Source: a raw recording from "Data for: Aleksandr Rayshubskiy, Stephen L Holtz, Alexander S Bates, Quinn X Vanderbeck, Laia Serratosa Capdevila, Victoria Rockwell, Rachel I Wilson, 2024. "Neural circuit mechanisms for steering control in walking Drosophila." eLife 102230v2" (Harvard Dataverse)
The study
The paper concerns neural circuits for steering in walking flies. This part of the deposit holds 177 two-photon trials of the central complex, from four experimental and four control flies. File labels suggest that puffs, presumably ATP, were meant to activate P-EN1 neurons through the channel P2X2 while E-PG compass neurons were imaged; controls lack the P-EN1 driver.

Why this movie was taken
It is one trial of that collection, experimental fly 23, trial 16, not chosen for its content. The living fly was probably tethered on a ball; walking is not shown. Top: green is inferred GCaMP6f in E-PG neurons, magenta the red detector (source unknown). Bottom: green dF/F of the same field, black-red-yellow-white for 0 to 2.5, relative to each pixel's 20th percentile. The neuropil is not named (possibly the ellipsoid body seen obliquely). Inferred puffs: 3.7, 9.3, 20.7, 37.2, 58.6 s; substance, dose and site are unrecorded. 250 frames, 0.2421 s each, 0 to 60.5 s. Each averages 3 volumes of 16 planes (nominal 5 µm step), so depths overlap. Spatially smoothed, no motion correction: brain movement can change dF/F. No µm scale.

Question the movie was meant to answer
Does calcium activity in the imaged neurons change over the trial, where in the field, and is any change related in time to the puffs?

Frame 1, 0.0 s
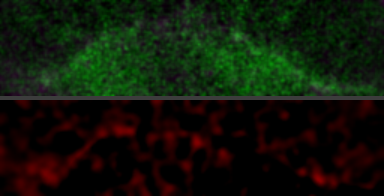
E-PG compass neurons each serve one sector of the ellipsoid body and send axons to the protocerebral bridge and the gall. In other work, recurrent excitation and broad inhibition confine their activity to a single bump that tracks the fly's heading. P-EN1 neurons carry heading and turning signals from the bridge back to the ellipsoid body, shifted by about one sector, and so push the bump around as the fly turns. If P2X2, an ATP-gated cation channel, is expressed in P-EN1 here, each puff should depolarize these cells, and the E-PG calcium would show whether their drive creates or relocates a bump.

At this moment, before the first inferred puff, the E-PG population shows no strong, compact peak of calcium. GCaMP fluorescence fills an arch of neuropil, brighter in its two flanks than between them, but this raw brightness also reflects indicator level and how much neurite overlaps in depth. Relative to its own low baseline, the neuropil is only weakly and patchily raised, mostly along the arch's outer margins. Similar patches lie outside the arch, so noise or slight brain movement probably explains much of this. A weak bump cannot be excluded, and heading cannot be read from one frame.

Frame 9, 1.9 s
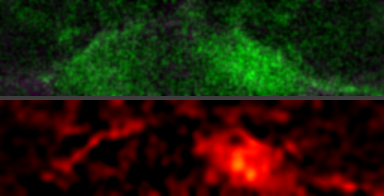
A group of E-PG neurons serving one part of the neuropil has abruptly become active. Their calcium stays near baseline until about 1.7 s, then rises within roughly one frame (0.24 s) across the interior of one flank, reaching a dF/F of just over 1 at its core. GCaMP brightens there in the raw signal too, while the opposite flank does not. A filled, one-sided patch argues for firing rather than brain movement, which better explains the thin streaks that flickered along both outer margins earlier.

The rise precedes the first inferred puff by nearly 2 s, so P2X2 activation of P-EN1 neurons is unlikely to have caused it if that timing is right. The circuit probably generated it itself, with recurrent excitation amplifying one set of E-PG neurons while inhibition restrains the rest, perhaps as the fly moved. It could be an emerging heading bump, but one frame cannot show whether it will persist or travel.

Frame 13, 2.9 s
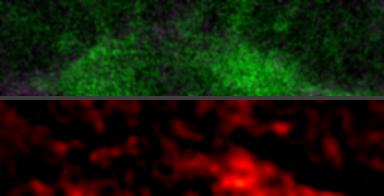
The active E-PG neurons stay the same broad group, but their activity weakens. Calcium in that flank peaks at about 2.2 s, with a dF/F near 1.2 across more of its core, then falls to roughly half that by 2.7 s. The drop over about half a second is compatible with reduced firing followed by GCaMP6f clearance, so these neurons probably fired a brief surge and then continued at a lower rate. The opposite flank never takes over, which argues against a large relocation of a bump.

At 2.9 s the signal partly recovers in the deeper part of the flank, while its outer margin drops to baseline. The raw arch shifts at the same time, so brain movement may explain both this and the apparent inward shift. Activity lasting over a second on one side fits a heading bump sustained by recurrent excitation, but does not prove one. All of this still precedes the first inferred puff, so it probably reflects the circuit's own fluctuations.

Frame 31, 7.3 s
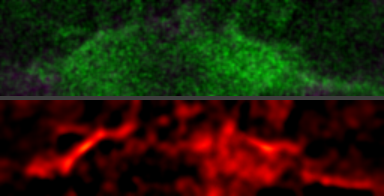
The E-PG neurons in the active flank lose their activity around the first inferred puff, then regain it about two seconds later. They are still moderately active at 3.6 s, but by 4.4 s their calcium is near baseline. A compact patch (dF/F about 1.2) now lies between the flanks at the field's lower edge, where raw GCaMP also fills in.

If the 3.7 s timing is right, this fits P-EN1 drive shifting a bump to neighbouring E-PG neurons, with inhibition silencing the original group. A spontaneous shift, perhaps with a turn, would look similar. The patch fades by 5.1 s and little activity remains at 5.8 s, so the bump may have collapsed or moved into neuropil outside the field.

By 6.6 s the original flank reactivates, and at 7.3 s a broad, moderate rise fills its interior, suggesting the bump returned. The sharp lines along both arch margins more likely reflect brain movement. One puff cannot establish cause.

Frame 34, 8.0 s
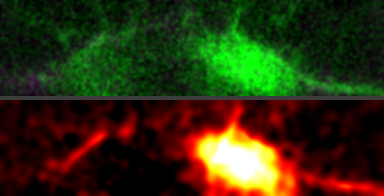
The E-PG neurons that had been reactivating in the original flank now surge into the strongest activity so far. Their calcium is modest at 7.5 s (dF/F just under 1), climbs to nearly 2 at 7.8 s, and by 8.0 s the core reaches the top of the scale, near or above 2.5, about twice the 2.2 s peak. Raw GCaMP brightens strongly in the same place, so brain movement cannot explain most of it.

The opposite flank's interior stays near baseline and looks dimmer in the raw signal. This contrast fits a bump sharpened by recurrent excitation and broad inhibition, though a depth shift could add to the dimming. A thin process leaving the active patch also brightens, and is probably a neurite bundle of the firing cells.

The surge comes about 4 s after the first inferred puff and over 1 s before the second, so direct P-EN1 activation by either is unlikely. Spontaneous dynamics, perhaps linked to movement, are more plausible.

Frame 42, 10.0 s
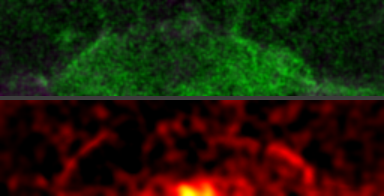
The E-PG neurons in the active flank stay strongly active for over a second, then fall almost silent around the second inferred puff (9.3 s) as a different group becomes active. Their calcium dips to about three quarters of its peak by 8.5 s, then rebuilds, and by 9.2 s most of the flank is at or above the top of the scale. By 9.7 s dF/F there is under 1, and by 10.0 s the interior is near baseline. Such a fast fall suggests firing stopped abruptly, probably through inhibition.

A compact patch appears between the flanks at the field's lower edge by 9.7 s, while the old site is still fading, and strengthens to about 1.7 by 10.0 s. The first puff was followed by the same sequence in nearly the same place. This repeat strengthens the idea that P-EN1 drive recruits a particular E-PG group, whose activity suppresses the old bump. The neuropil as a whole hardly moves between 9.2 and 10.0 s, so displacement is a poor explanation. A turn could contribute, and the edge may cut off part of the new bump.

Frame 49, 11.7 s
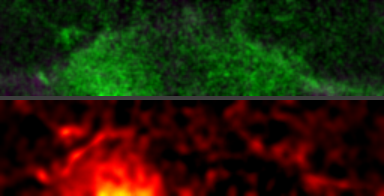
The E-PG group recruited around the second puff holds its activity for about a second, then gives way to a group in one flank. The compact patch between the flanks stays in place through 10.7 s (dF/F about 1.7 or more), then is nearly gone by 11.2 s, when both flanks are only weakly raised. One flank's interior then wins, rising to about 1 by 11.4 s and about 1.8 at its lower edge by 11.7 s, with raw GCaMP brightening there.

The weak, shared stage looks more like a jump, with groups competing through inhibition, than a smooth sweep, although the bump could have travelled below the field edge. Loss of the patch 1.5–2 s after the puff fits waning P-EN1 drive, but a turn could do the same. The winning flank is the one opposite the pre-puff bump, so the old group has not simply returned. A thin rim on the pre-puff flank's outer margin brightens and fades with the midline patch while the neuropil stays nearly still. It more probably reports calcium in neurites of the recruited cells than brain movement, although a small local deformation cannot be excluded.

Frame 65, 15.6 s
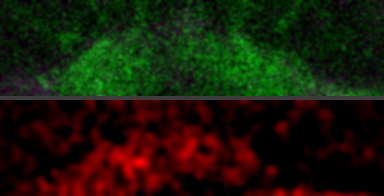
The E-PG group that won the flank after the second puff stays active for about two more seconds in pulses, then loses its dominance with no puff nearby. Its calcium peaks at a dF/F of about 2.3 at the lower edge at 11.9 s, is still about 1.8 at 12.4 s, sags to about 1 by 12.9 s, and surges again at 13.6 s to about 1.8, now deeper inside the flank, where raw GCaMP also brightens. The neuropil meanwhile shifts slightly the other way, toward the lower edge, so brain movement does not account for this inward step. The bump probably moved to neighbouring neurons as firing fluctuated.

By 14.3 s activity has roughly halved, and at 14.8–15.6 s only weak, patchy calcium (mostly about 0.5) extends from this flank through the middle toward the inner part of the other. The compact bump has probably flattened as recurrent excitation weakened and inhibition relaxed; a bump beyond the field edge is an alternative. Bump loss therefore does not require a puff, which weakens the causal reading of the earlier silencing.

The spot outside the arch stays bright at 12.9 s but fades as the flank surges, so movement probably contributes to it.

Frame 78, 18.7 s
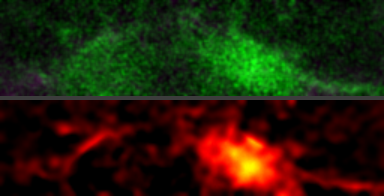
The E-PG population falls nearly silent for about two seconds, then one group in a single flank fires abruptly. The weak, shared calcium left at 15.6 s fades through 17.0 s, and by 18.2 s only patches resembling background remain. By 18.7 s the flank opposite the one that led after the second puff reaches a dF/F of about 1.8 at its core, with matching GCaMP brightening in the raw signal. The process leaving this flank also brightens, as in the 8.0 s surge, so the same neurons are probably active again.

With no visible sweep across the middle, a bump probably re-formed here, as recurrent excitation amplified one group while inhibition restrained the rest; re-entry from outside the field remains possible. The onset comes about 9 s after the last inferred puff and 2 s before the next, so it is probably spontaneous or movement-linked. The streak along the quiet flank's outer margin is more likely brain movement.

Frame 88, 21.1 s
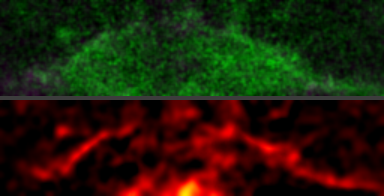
The E-PG neurons in the re-formed bump fire in surges, then fall nearly silent just after the third inferred puff (20.7 s) as a group between the flanks becomes active. Their calcium drops to a dF/F below 1 at 19.2 s, rebuilds, and exceeds the top of the scale by 19.9 s, with strong raw GCaMP brightening. It is still above 2 at 20.7 s. By 21.1 s that flank's interior is near baseline, while a compact patch (about 1.5) stands at the field's lower edge.

This is the third puff followed by nearly the same switch, which strengthens the case that the puff drives it. P-EN1 neurons probably excite a fixed E-PG group, and inhibition then extinguishes the old bump. The dip at 19.2 s shows that rapid falls also occur without puffs, so the repeated new location is the stronger evidence.

The neuropil shifts by about 6% of the field's height between 19.7 and 20.7 s, before the puff, and is already displaced when the old flank still leads and no midline patch is visible. That displacement alone therefore did not create the patch, though it may expose more of it. A turn could still contribute, and only control flies could separate these.

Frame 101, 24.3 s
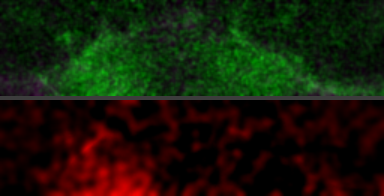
The E-PG group recruited around the third puff peaks at 21.6 s, with a dF/F above 2 at the field's lower edge, then hands over to neurons in one flank. The midline patch flickers, with a weaker 22.1 s and a rebound to about 1.9 at 22.4 s, before it fades. From 22.8 s the strongest calcium lies in the inner part of the flank opposite the pre-puff bump, reaching about 1.8 at 23.1 s. This is the flank that also led after the second puff, so the drive may reset the bump to a site from which it later drifts or jumps. A turn could do the same.

The new group soon weakens, and at 23.8 s the neuropil is near baseline. By 24.3 s the same flank is broadly active again (about 0.8), and its raw GCaMP brightens. The bump probably flattened and re-formed, though it may have left the field.

The bright rim on the other flank's outer margin at 21.6–22.4 s rises and falls with the midline patch, while the neuropil settles back toward its usual place. Calcium in neurites of the recruited cells is therefore a better explanation than displacement of the whole brain, although local bulging remains possible.

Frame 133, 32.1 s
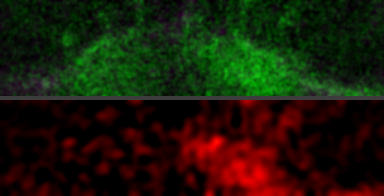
The E-PG group in the flank that led after the third puff fires in two weakening pulses and then falls quiet, and neurons in the opposite flank later take over. The first group's calcium reaches a dF/F of about 1.4 at its core at 24.8 s, sags to about 0.5 by 25.5 s, recovers to about 1 at 25.8 s and is near baseline by 27.0 s. The other flank's interior then rises to about 0.6 at 28.2 s, sinks back to weak, patchy activity through 30.9 s, and reaches about 0.9 at 32.1 s, with raw GCaMP brightening to match.

This is the flank that surged before the second and third puffs, so the post-puff site is not permanent. Several seconds of quiet separate the two bumps and no activity crosses the middle, so the bump probably collapsed and re-formed after a faltering start, unless it crossed below the field edge. No puff occurred, and no compact midline patch appears here, which supports its link to puffs. The sharp margin streaks at 28.2–29.4 s accompany a small shift of the whole neuropil, so that first rise is less secure.

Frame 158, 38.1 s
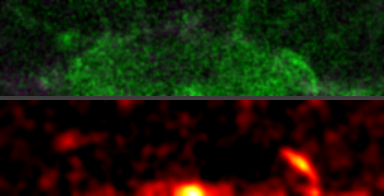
The E-PG bump flares, falters, recovers strongly, and then switches to the midline group after the fourth inferred puff (37.2 s). Calcium in the leading flank peaks at a dF/F of about 1.5 at 32.6 s, is near 1 at 33.0 s and sinks to about 0.5 by 35.0 s. By 36.2 s it has surged to about 1.7 and by 36.7–36.9 s to about 2.3, with strong raw GCaMP brightening. Its process is bright with it at 37.2 s, when the neuropil is in its usual place, so the same neurons are probably firing. This recovery needs no puff.

By 37.7 s that flank's interior is at baseline, while a compact midline patch has appeared at the field's lower edge and exceeds 2 by 38.1 s. Four puffs followed by one destination make chance turns a less likely explanation and fit P-EN1 drive recruiting a fixed E-PG group, with inhibition silencing the old bump.

The rim on the silenced flank's outer margin brightens again, as after the third puff. The neuropil shows no sustained displacement between 37.2 and 38.1 s, so the switch is not explained by tissue lifted into view. The rim may report calcium in neurites of the recruited cells or a local deformation. Control flies remain essential for the cause.

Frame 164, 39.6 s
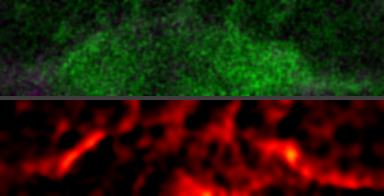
The midline E-PG group loses its dominance about 1.5–2 s after the fourth puff, as after earlier puffs, and no flank has clearly taken over. Its calcium stays above a dF/F of 2 at 38.4 s, falls to about 1.2 and breaks up by 38.9 s, and by 39.4 s is a weak band (mostly below 1) along the lower edge, from the midline toward the pre-puff flank. Waning P-EN1 drive probably lets the bump flatten or drift that way. A smaller midline patch (about 1.2), slightly nearer that flank, returns at 39.6 s, so this could be a pause in firing rather than an end.

The rim on the pre-puff flank's margin stays bright through 39.1 s, slightly longer than the compact patch. Until then the neuropil has moved little. Between 39.1 and 39.6 s the whole neuropil jumps, ending about 7% of the field's height away from the lower edge, and both margins light up. This jump comes about 2 s after the puff, too late to have caused the switch. It would bring neuropil from below the field into view, so the returning patch is less secure.

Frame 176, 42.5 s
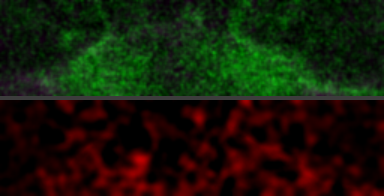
The midline E-PG group fades out slowly, and neurons in the pre-puff flank then fire only briefly. Midline calcium is about 0.8 dF/F at 40.1 s and lingers as a weak patch along the lower edge until 41.1 s, almost 4 s after the fourth puff. Faint activity appears in the pre-puff flank at 41.5 s. By 42.0 s its interior reaches about 1, with raw GCaMP brightening there and little activity opposite, so firing is likely. By 42.5 s it is back to weak, patchy calcium, a fall fast enough to suggest firing stopped and GCaMP6f cleared. A bump probably began to form but recurrent excitation failed to sustain it. The small spot now in the other flank (about 0.7) is too weak to call a new bump.

The streaks on both margins persist to about 41.5 s over quiet interiors, and the whole neuropil stays displaced by about 4–7% of the field's height until then, so they mainly reflect movement. The displacement also exposes more neuropil at the lower edge, so part of the lingering midline signal may not be firing. The process brightens during this displacement too, so on its own it does not prove firing.

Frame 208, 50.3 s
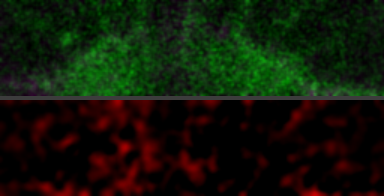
The E-PG population forms no strong bump for about eight seconds, but neurons in the flank opposite the pre-puff one twice become weakly active. The small spot there lingers at 43.0–43.7 s (dF/F about 0.7) and is gone by 45.2 s. At 45.7–46.4 s the pre-puff flank shows a diffuse rise of about 0.6, but the neuropil shifts as it ends and isolated spots appear outside it, so brain movement may contribute. From 47.4 to 48.6 s the opposite flank holds a broad, weak bump of about 0.8–1, first along its lower edge and then through its interior, with raw GCaMP brightening there. It fades by 49.1 s and returns briefly at 49.8–50.1 s (about 0.7), leaving weak patches at 50.3 s.

A rise that fills one flank for over a second while the other stays at baseline is probably real firing. Recurrent excitation seems able to hold this bump only weakly. In other work, faster walking goes with a stronger E-PG bump (PMC5440168), so a slow or standing fly could explain this, but walking is not shown. No puff occurs and no compact midline patch is seen, consistent with that patch being puff-linked.

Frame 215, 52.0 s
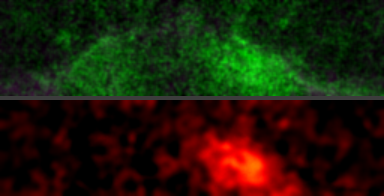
A group of E-PG neurons in one flank abruptly breaks the long quiet period. Their calcium is still near baseline at 51.8 s, then within one frame (0.24 s) a filled patch reaches a dF/F of about 1.2 at its core, with a weaker skirt toward the midline. Raw GCaMP brightens in the same place while the other flank stays dim, so synchronous firing explains this better than brain movement.

This is apparently the flank that led before the second, third and fourth puffs. Its neurons may be recruited again because the fly faced a similar heading, but that is a guess. With about 15 s since the last inferred puff and over 6 s before the next, recurrent excitation probably ignited the bump spontaneously or as the fly moved.

Weak patches across the middle and opposite flank at 50.5–51.0 s fade by 51.5 s. Thin streaks and arch shifts accompany them, so they are more likely movement than a bump travelling here.

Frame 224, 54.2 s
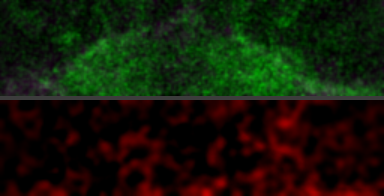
The E-PG bump that ignited at 52.0 s lasts little more than a second and then collapses. Calcium in the flank peaks at a dF/F of about 1.9 at 52.2 s and stays high, at about 1.3–1.6, until 53.0 s with only small shifts of its core, so these neurons probably kept firing as a stable group rather than passing activity around the ring. By 53.5 s it has roughly halved, with the remnant strongest toward the field's lower edge, and by 53.9 s the interior is near baseline and raw GCaMP has dimmed to match. Firing probably stopped abruptly, through inhibition or failing recurrent excitation, although the bump may have slipped below the field.

This collapse comes over 4 s before the next inferred puff and is nearly as fast as the puff-linked ones, so rapid silencing alone is not a puff signature. No compact midline patch replaces it: the weak spots along the lower edge at 54.2 s (about 0.6) are scattered and could be movement. The midline group's recruitment therefore remains the more specific sign of a puff.

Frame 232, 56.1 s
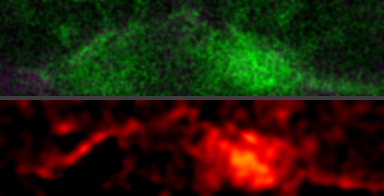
The E-PG population goes quiet for about a second, then a bump rebuilds in one flank, the one that held it at 52.0–53.5 s. Calcium there is near baseline at 54.9 s, rises weakly at the lower edge by 55.2 s (dF/F about 0.4), fills more of the interior at 55.4–55.9 s (about 0.6, then 0.9) and jumps to about 1.5 at its core by 56.1 s. Raw GCaMP brightens there while the other flank dims, so firing explains the final rise better than movement.

The 52.0 s bump appeared within one frame, but this one seems to build for about a second before accelerating. That fits recurrent excitation amplifying a weak start, or a bump entering from outside the field. However, the whole neuropil swings back and forth by several percent of the field's height between 55.0 and 56.1 s, so the weak early rise and its lower-edge beginning are less secure than the peak. The same behaviour that moves the brain, perhaps a bout of walking, could also have driven the bump, which is a guess. It starts over 3 s before the next inferred puff, so that puff cannot have caused it.

The streak along the quiet flank's margin probably reflects this movement. The process brightens simultaneously, so it adds little evidence for firing.

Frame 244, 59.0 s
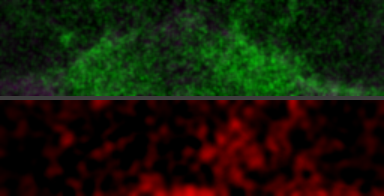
The E-PG bump surges to one of its strongest peaks, then goes nearly silent just after the fifth inferred puff (58.6 s). Its calcium dips slightly at 56.6 s, exceeds the top of the scale at 57.1 s and declines over 1.5 s to a dF/F of about 1.6, with its brightest part moving slightly toward the midline. The process brightens at 57.1–57.6 s without margin streaks, so it is better evidence of firing here than at 56.1 s.

Between 58.6 and 59.0 s the flank drops to about 0.4, and raw GCaMP dims. This break from the slow decline suggests firing stopped abruptly, probably through inhibition. A weak patch (about 0.8) now sits at the midline's lower edge, where the earlier puffs recruited a group. That fits the start of P-EN1-driven recruitment, but a patch this faint could be noise. The neuropil stays almost still throughout the silencing and no margin streak appears, so displacement is an unlikely cause of it.

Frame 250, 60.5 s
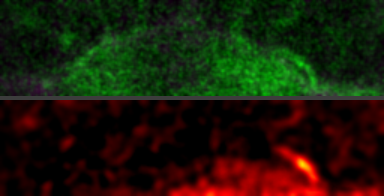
The fifth puff (58.6 s) is followed by recruitment of the same midline E-PG group, which now begins to lose dominance. Its calcium climbs from a dF/F of about 0.8 to 1.4 by 59.3 s and about 2 by 59.5 s, with raw GCaMP brightening at the field's lower edge, so the faint patch at 59.0 s was probably its onset. From 60.3 s the peak weakens, and by 60.5 s a broad band (about 0.7–1.1) reaches into the pre-puff flank's lower interior. As after the fourth puff, waning P-EN1 drive probably lets the bump drift or re-form toward its old site.

The rim on the pre-puff flank's outer margin brightens from 59.3 s, one frame after the patch begins, while the neuropil as a whole moves by no more than about 2% of the field's height. Displacement therefore does not explain the switch. The rim more probably reports calcium in neurites of the recruited cells, although a local bulge of the margin remains possible.

Five puffs with one destination, alongside spontaneous surges and collapses, support puff-linked recruitment; only controls can attribute it to P-EN1.

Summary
E-PG neurons represent heading as a single calcium bump in the ellipsoid body, and P-EN neurons, which project to neighbouring sectors, can push it around the ring (PMC5440168). Here the two flanks are never strongly active together, which fits one bump in an obliquely seen ellipsoid body better than the protocerebral bridge, where that work saw two.

The E-PG population alternated between quiet and one-sided activity. One flank fired from 1.9 s, surged at 7.8–9.5 s and led again at 18.7–20.7, 32.1–33.0, 36.2–37.2, 52.0–53.0 and 55.4–58.6 s. The opposite flank led at 11.4–14.3 and, in pulses, 22.8–26.2 s. Several bumps formed or collapsed without a nearby puff. From about 42.5 to 51.8 s only weak bumps appeared, mainly in the opposite flank at 47.4–48.6 s.

After each inferred puff the first flank fell near silent and, within 0.3–0.7 s, a compact patch between the flanks, at the field's lower edge, became the strongest activity. It usually weakened within about two seconds, and activity then moved to either flank or faded. P-EN1 drive with inhibition of the old bump is a plausible mechanism, but it was not observed directly.

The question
Mostly answered for this trial. E-PG calcium clearly changes, in both flanks and at the lower midline. The puff-related change is the switch to the midline group after all five puffs (from 4.4, 9.7, 21.1, 37.7 and 59.3 s); in no frame outside the 3 s after a puff does a strong midline patch lead. Flank surges and collapses also occur without puffs, so neither alone marks a puff.

Bulk brain movement does not explain the switch: the large shifts (about 3, 7, 20, 39, 51 and 56 s) are not locked to puffs. Two other experimental flies also reached similar activity patterns after their puffs (mean correlation between puffs 0.97 and 0.67; 0.85 here), whereas one active control did not (0.32). A second control had almost no bump and tells little. This supports a role for P-EN1, but one informative control trial cannot settle it. Puff times and substance are inferred, walking is unseen, and the lower edge may cut off the bump.

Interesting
1. All five puffs arrived while the same flank was active, so a fixed destination and a fixed shift look alike here. In experimental fly 17 a bump in one case and near-quiet in five led to the same site, which favours a fixed destination, perhaps set by where the ATP reaches. Fly 19's destinations varied more. Confidence is moderate. Puffing at many bump positions in one fly would decide.

2. After the midline group weakens, the next bump varies: the opposite flank after the second and third puffs, but the pre-puff flank, sometimes briefly, after the first, fourth and fifth. Heading input or chance competition could decide which group wins. Confidence is moderate, because bumps may leave the field. Imaging the whole ring with walking and visual cues recorded would test this.

3. A rim on the first flank's outer margin brightens with the midline patch, most clearly after the last four puffs. Neural activity accounts for about three quarters of its variation, and whole-brain displacement for about 6%. It is probably calcium in neurites, perhaps of the recruited cells, though a local deformation could add. A structural marker in these neurons would separate the two.

